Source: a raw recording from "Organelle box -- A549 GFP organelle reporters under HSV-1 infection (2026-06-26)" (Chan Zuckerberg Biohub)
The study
Live A549 human lung adenocarcinoma cells, each well carrying one GFP-tagged organelle marker (NPM1, H2BC21, SLC3A2, ACTB, G3BP1 or CLTA), are left uninfected or given mCherry-tagged herpes simplex virus 1 (HSV-1) at MOI 3 and imaged on a spinning-disk confocal.

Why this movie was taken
It is one of 32 infected fields (wells B6, C6) with the CLTA marker; 9 uninfected fields (well A6) are controls. The collection pairs organelle reporters with label-free, virus and DNA images; this field was not chosen for what it shows. Top left: GFP-CLTA (clathrin-coated vesicles), maximum projection that may not span the cells' whole depth. Top right: label-free phase, reconstructed from brightfield, one plane. Bottom left: viral mCherry, which fills infected cells, one plane. Bottom right: Hoechst (DNA), one plane. Seven frames, at 0, 3, 6, 9, 12, 15 and 18 h after virus was added; 0.352 µm per pixel. Cells can move, divide or detach unseen between frames. Contrast is fixed, fluorescence has gamma 0.7 and bright parts can saturate; bleaching, drift and focus are uncorrected.

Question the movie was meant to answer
No specific question is stated; in general, do the clathrin marker, cell shape, viral mCherry and DNA stain change over 18 h after virus addition, and if so, when and in which cells?

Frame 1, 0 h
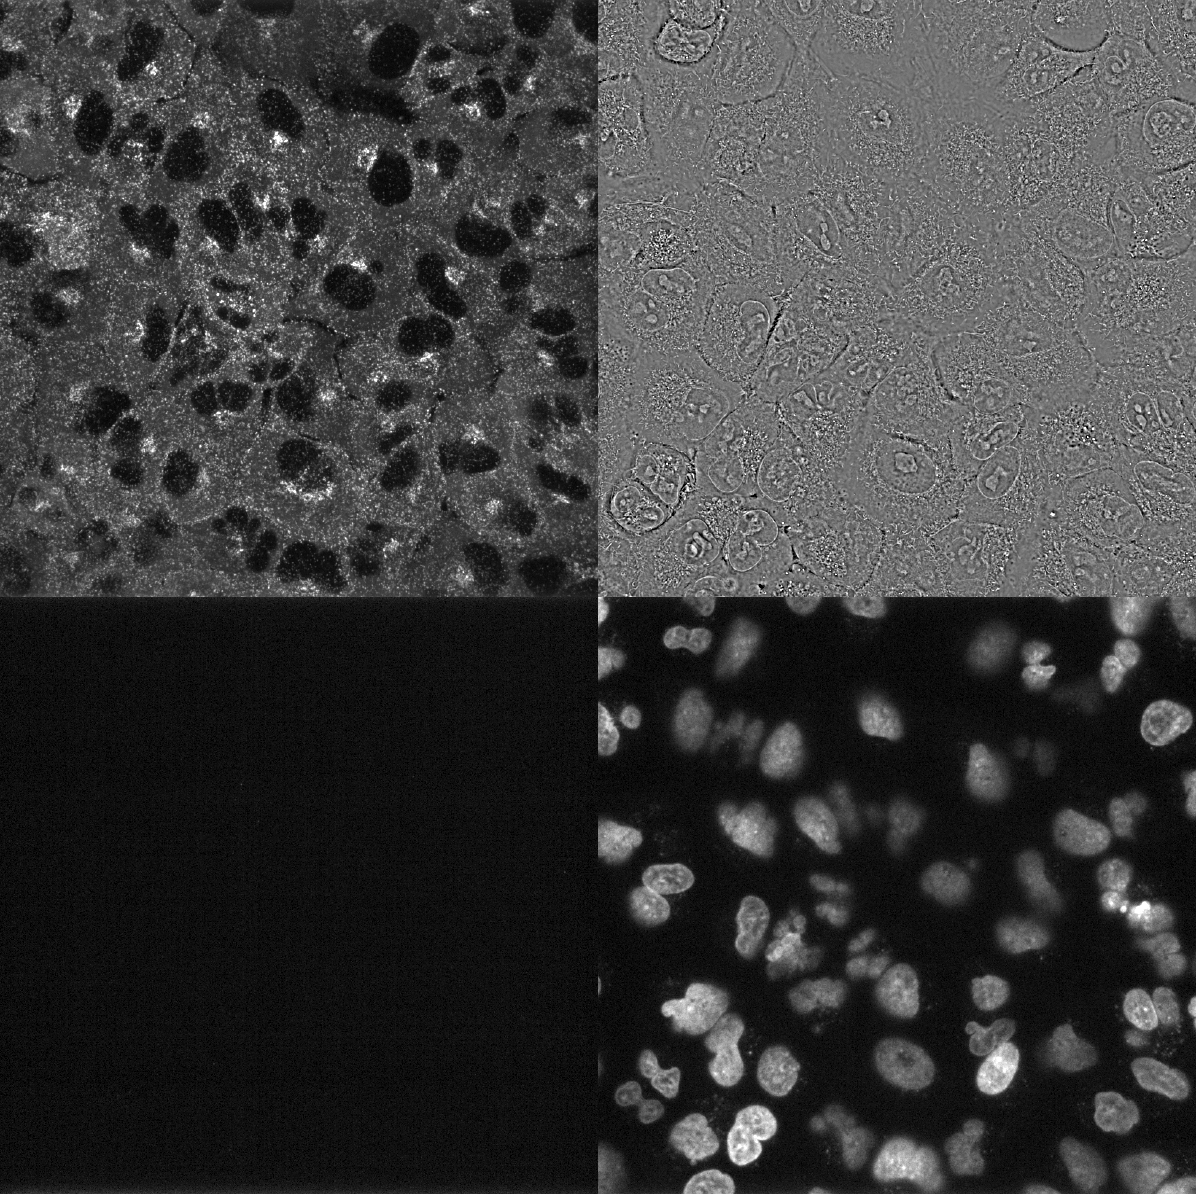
These A549 lung epithelial cells run clathrin traffic from two main sites. Clathrin light chain A, with heavy chain, assembles coats that bud vesicles from the plasma membrane during endocytosis and from the trans-Golgi network and endosomes during sorting. GFP-CLTA shows both populations here: fine puncta scattered across each cell, probably coated pits and vesicles, and dense clusters beside many nuclei, probably Golgi and endosomal coats. The haze between them is likely unassembled cytosolic clathrin, which is excluded from the nuclei; the few puncta overlying nuclei probably sit on membrane above or below, merged by the projection.

HSV-1 delivers its genome to the nucleus, where it is transcribed, replicated and packaged; capsids then acquire their final envelope on cytoplasmic membranes derived from the trans-Golgi and endosomes. The experiment therefore asks whether infection reorganizes clathrin traffic as viral mCherry accumulates.

At 0 h no cell shows mCherry above background, so viral expression is not yet detectable, though virus may already be bound or entering. The monolayer is nearly confluent and mostly spread, with clear nucleoli. Many nuclei are already lobed or split into several pieces, perhaps reflecting earlier faulty divisions, so irregular nuclei later cannot by themselves be attributed to HSV-1.

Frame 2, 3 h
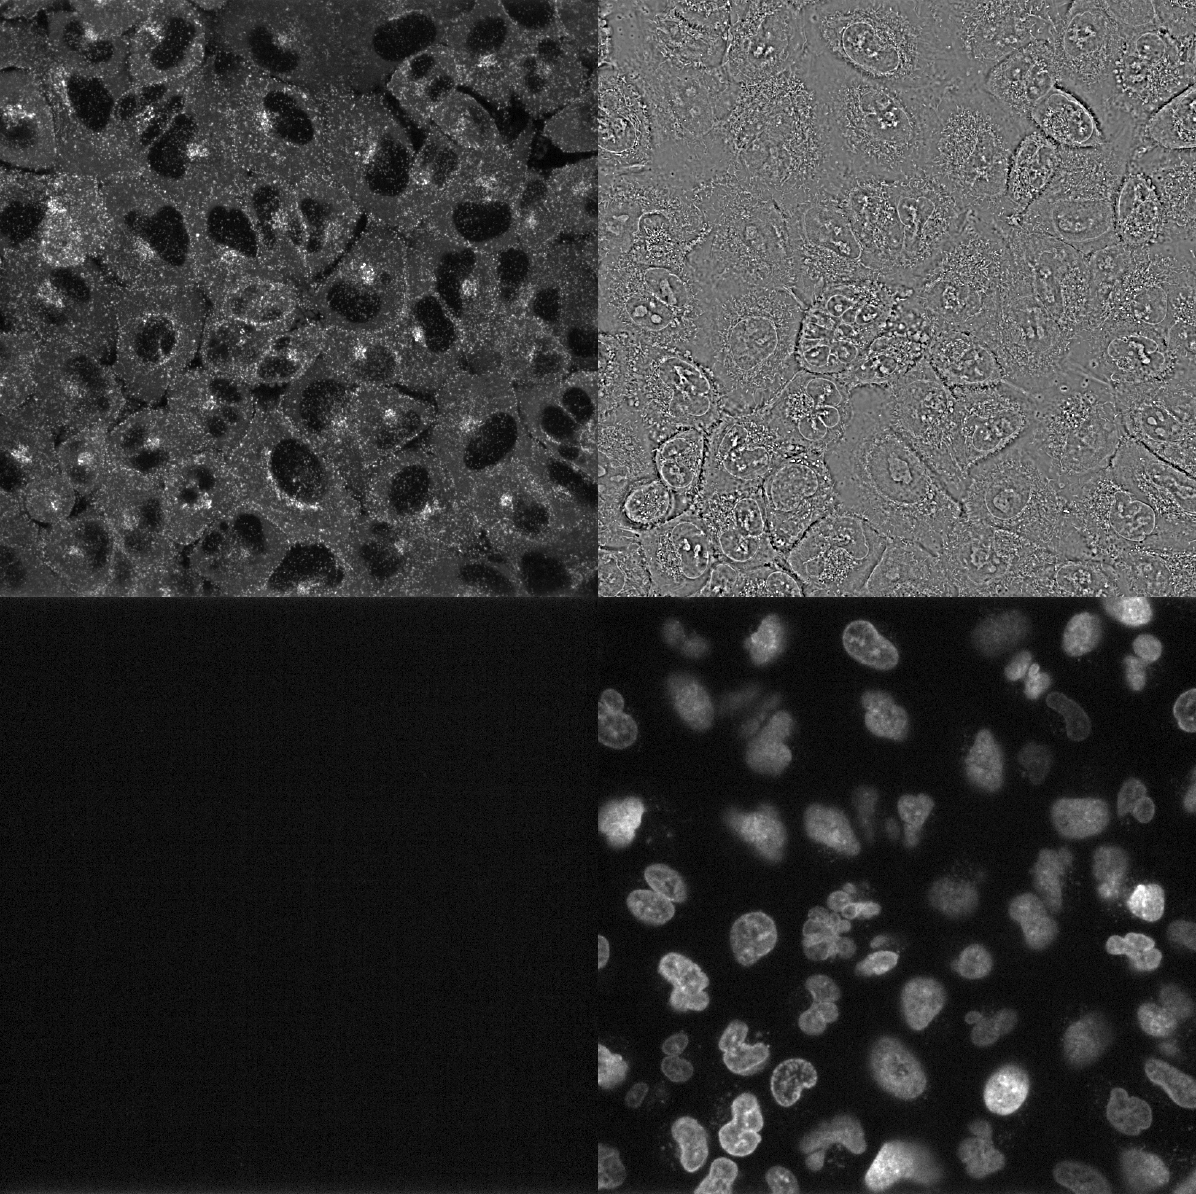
The infection, if under way, is still below what the reporter can show: no cell has mCherry above background at 3 h. In other HSV-1 infections, genomes reach the nucleus and immediate-early genes start within these first hours, so the virus may already be working silently here.

The visible change is in the monolayer. Several cells have drawn in their edges, opening narrow cell-free gaps where neighbours had touched, and their borders look thicker and sharper in phase, most clearly near the upper right and around the central multilobed cells. Actomyosin contraction or weakened adhesion could cause this. The loss is small, from about 2.5% to 3.5% bare surface. Cells in three uninfected fields spread into open space over the same hours, so imaging alone does not drive retraction; those fields started sparser, however, and early infection, inoculum handling or ordinary motility all remain possible.

Clathrin traffic looks intact, with scattered puncta and juxtanuclear clusters both persisting. Nuclei have shifted and turned, but nucleoli remain clear and the lobed shapes, already present at 0 h, show no consistent chromatin change.

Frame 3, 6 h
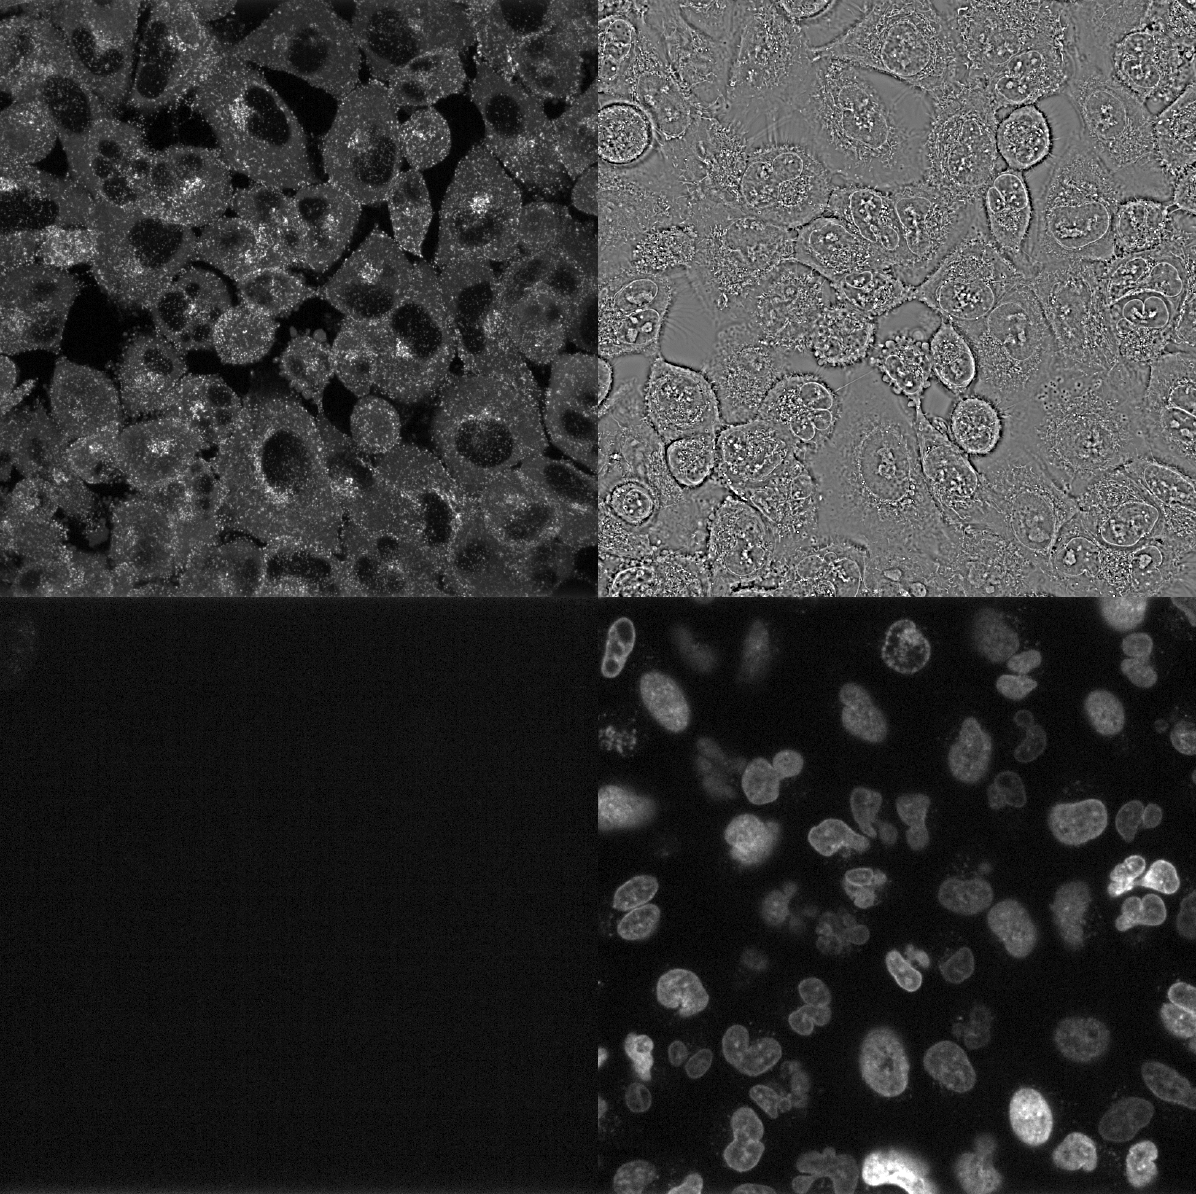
The monolayer is now losing its continuity. Cells have pulled in their margins, so the narrow gaps of 3 h have become broad cell-free spaces (about 3.5% to 8.5% of the surface), and several cells have rounded up. Two of these, right of centre and upper right, keep lobed interphase nuclei, so mitotic rounding does not explain them; a central cell is also blebbing. Loss of adhesion with cortical contraction is probable. HSV-1 is known to cause such rounding, and uninfected fields keep closing their gaps at this time, so infection or the inoculum is likelier than imaging stress.

The first viral expression is very faint mCherry in one cell at the upper-left edge. Its own nucleus has a bright DNA rim around hollow interiors that the mCherry fills, as when viral replication compartments displace chromatin. An upper-central nucleus also has clumped, peripheral chromatin without mCherry; early infection or prophase could explain it.

Clathrin puncta persist, so coats still assemble, but fewer juxtanuclear clusters stand out as compact bright patches than at 3 h. Golgi–endosome membranes may be starting to loosen, although thicker cytoplasm in compact cells also lowers the contrast.

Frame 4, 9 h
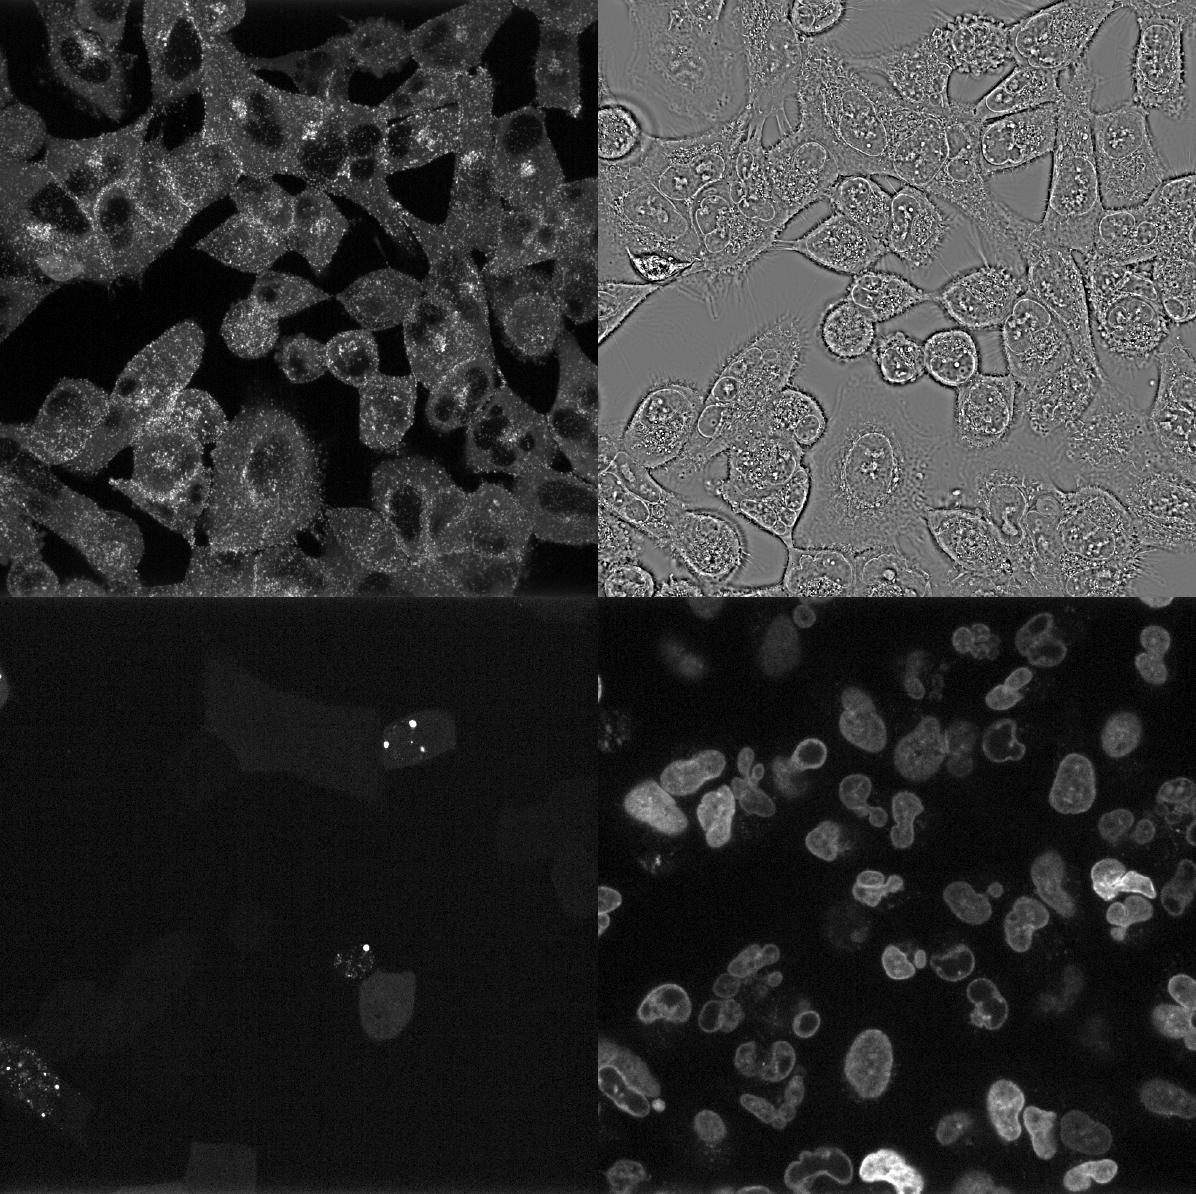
HSV-1 has entered productive expression in many cells at once, most of them only just. Viral mCherry now fills about fifteen cells, most barely above background and a few clearly, and its brightest foci may be aggregates or degradative compartments. In several of these cells, including the compact ones right of centre, upper right and lower left, Hoechst has shifted from the nuclear interior to a thin, uneven rim. Viral replication compartments are known to push host chromatin aside like this (PMC6832731). The order differs between cells: some rimmed nuclei lack clear mCherry, whereas the large multinucleate upper cell already expresses it with its nuclei still filled and mottled.

Rounding and retraction have spread, leaving about a quarter of the surface bare, with fine retraction fibres. Even mCherry-negative cells retract, while a large flat cell low in the field stays spread with intact-looking chromatin, so infection is probably asynchronous.

Clathrin puncta persist in the mCherry-positive cells, so coat assembly has not collapsed. Compact juxtanuclear clusters remain in some cells but are clearly fewer than at 0 h; brighter, denser signal elsewhere may partly reflect cell compaction.

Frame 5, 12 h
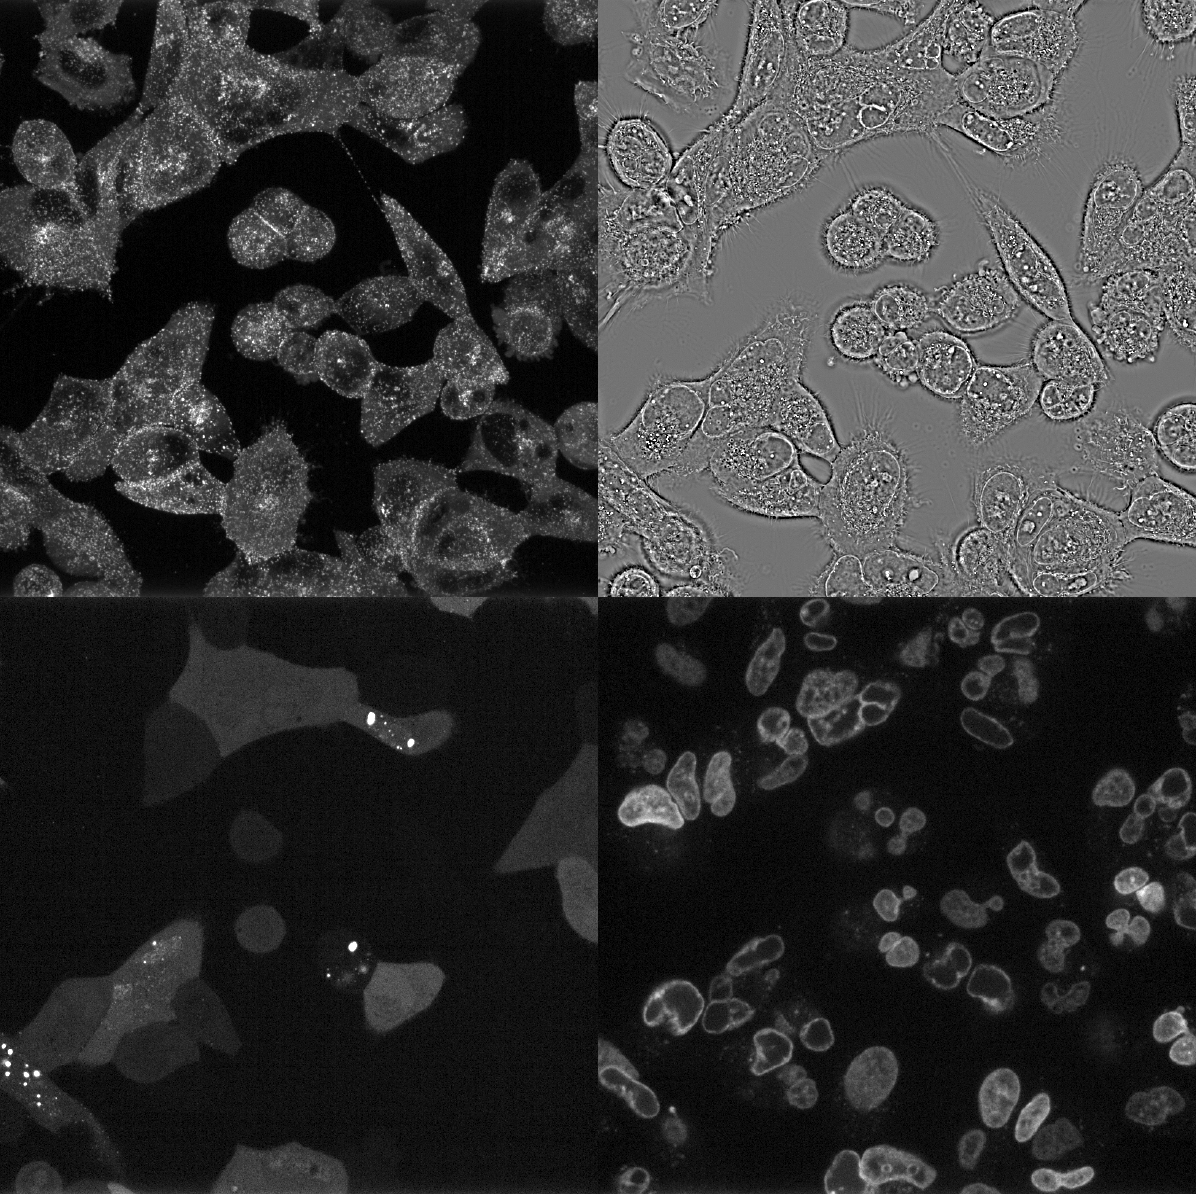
HSV-1 expression has spread to more cells and strengthened in those already expressing. Viral mCherry is now clear over more than a third of the cell-covered area, against about a tenth at 9 h, at very different levels, as expected if infections began or progressed asynchronously; onset is known to vary by more than 3 h between cells at similar MOI (PMC5671993). The new positives could be slow first-round infections or, less certainly, early spread. Many positive cells, including the lower-left group, have chromatin confined to a rim, strengthening the link to viral replication compartments.

Retraction does not track mCherry simply. A large multinucleate, positive cell in the upper field stays spread, whereas the flat cell noted low in the field at 9 h has now contracted, with spiky margins, no clear mCherry and intact-looking chromatin. Pre-reporter infection or general stress could explain it. Near the centre, neighbours have separated into a rounded cluster.

Clathrin puncta persist, even in strongly positive cells. Many juxtanuclear clusters have loosened into broader granular clouds, also in the still-spread upper cell, so rounding alone does not explain it. Golgi dispersal, known in HSV-1-infected cells (PMC5572415), is a likely cause. The bright seam inside the rounded cluster is probably coats on apposed membranes seen edge-on.

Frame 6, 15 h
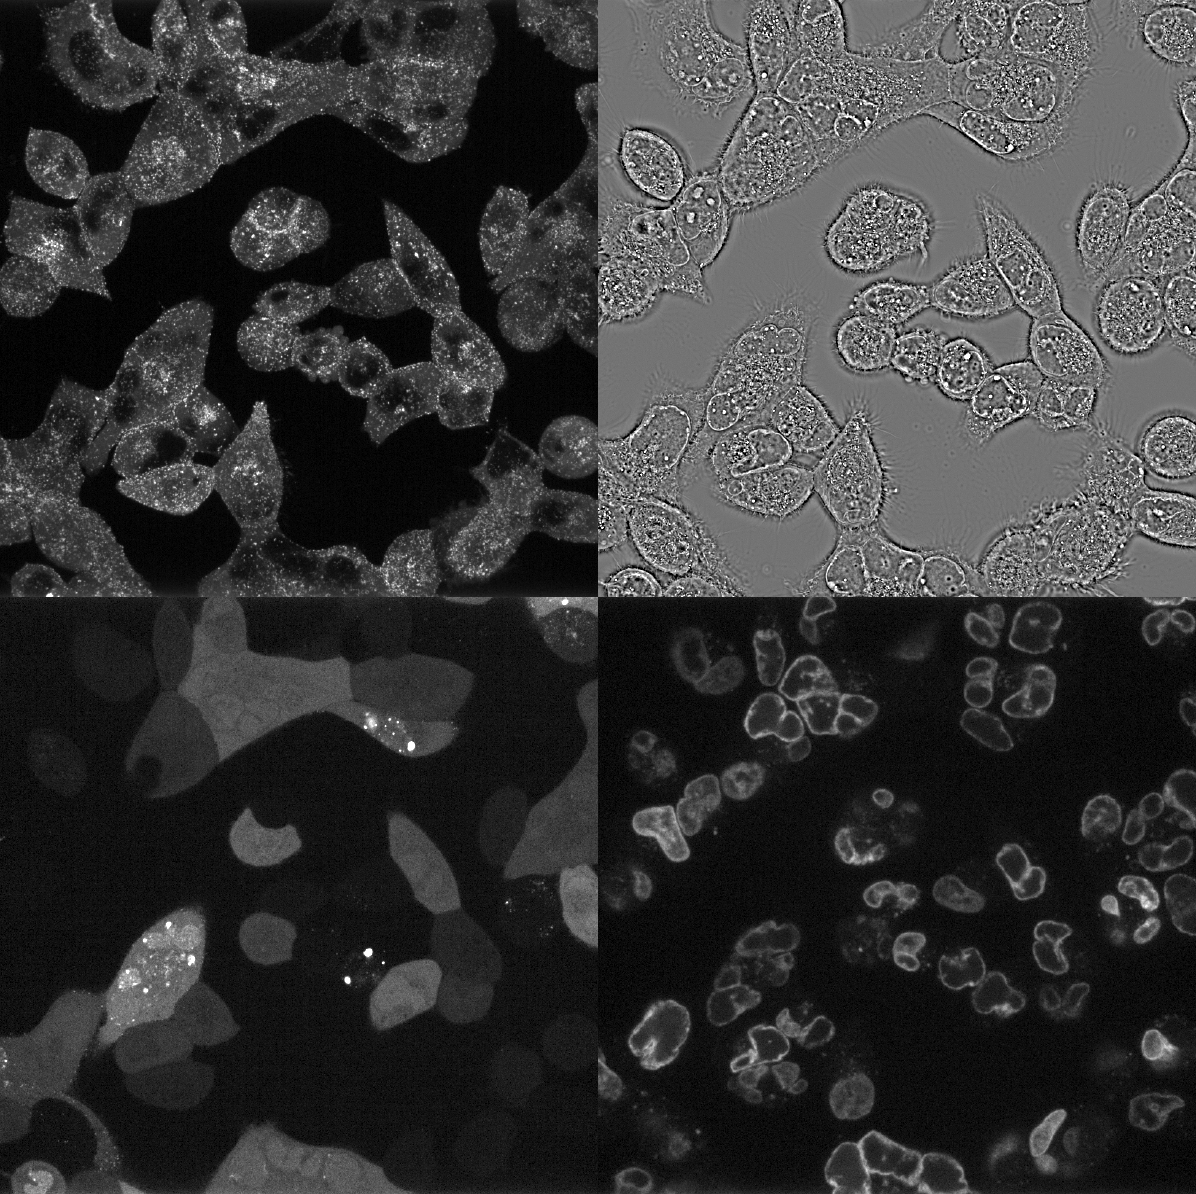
HSV-1 gene expression is still both strengthening and recruiting cells: viral mCherry is brighter in established positives, faintly visible in several newly positive cells, and clear over about two thirds of the cell-covered area. The spindle-shaped cell right of centre is informative. Its lobed nucleus already had rimmed chromatin at 12 h with mCherry barely above background, and the reporter fills it strongly only now, supporting the 9 h idea that nuclear remodelling can precede clear reporter. In the large multinucleate upper cell, the nucleus that was still mottled at 12 h has become hollow like its partners, probably as replication compartments expand, yet the cell remains spread.

Touching cells keep sharply different mCherry levels; in the central cluster, one crescent-shaped cell is positive beside dark partners. Infection has therefore not visibly fused them, despite their tighter packing. The contracted low-field cell is narrower still but lacks clear mCherry and a hollow nucleus, so stress or earlier-stage infection remains possible.

Clathrin puncta persist in strongly positive cells, indicating no wholesale coat loss. Compact juxtanuclear clusters, however, are now scarce; broad granular clouds have replaced them, as if the Golgi–endosome membranes that gather coats had dispersed. Trafficking rates cannot be judged.

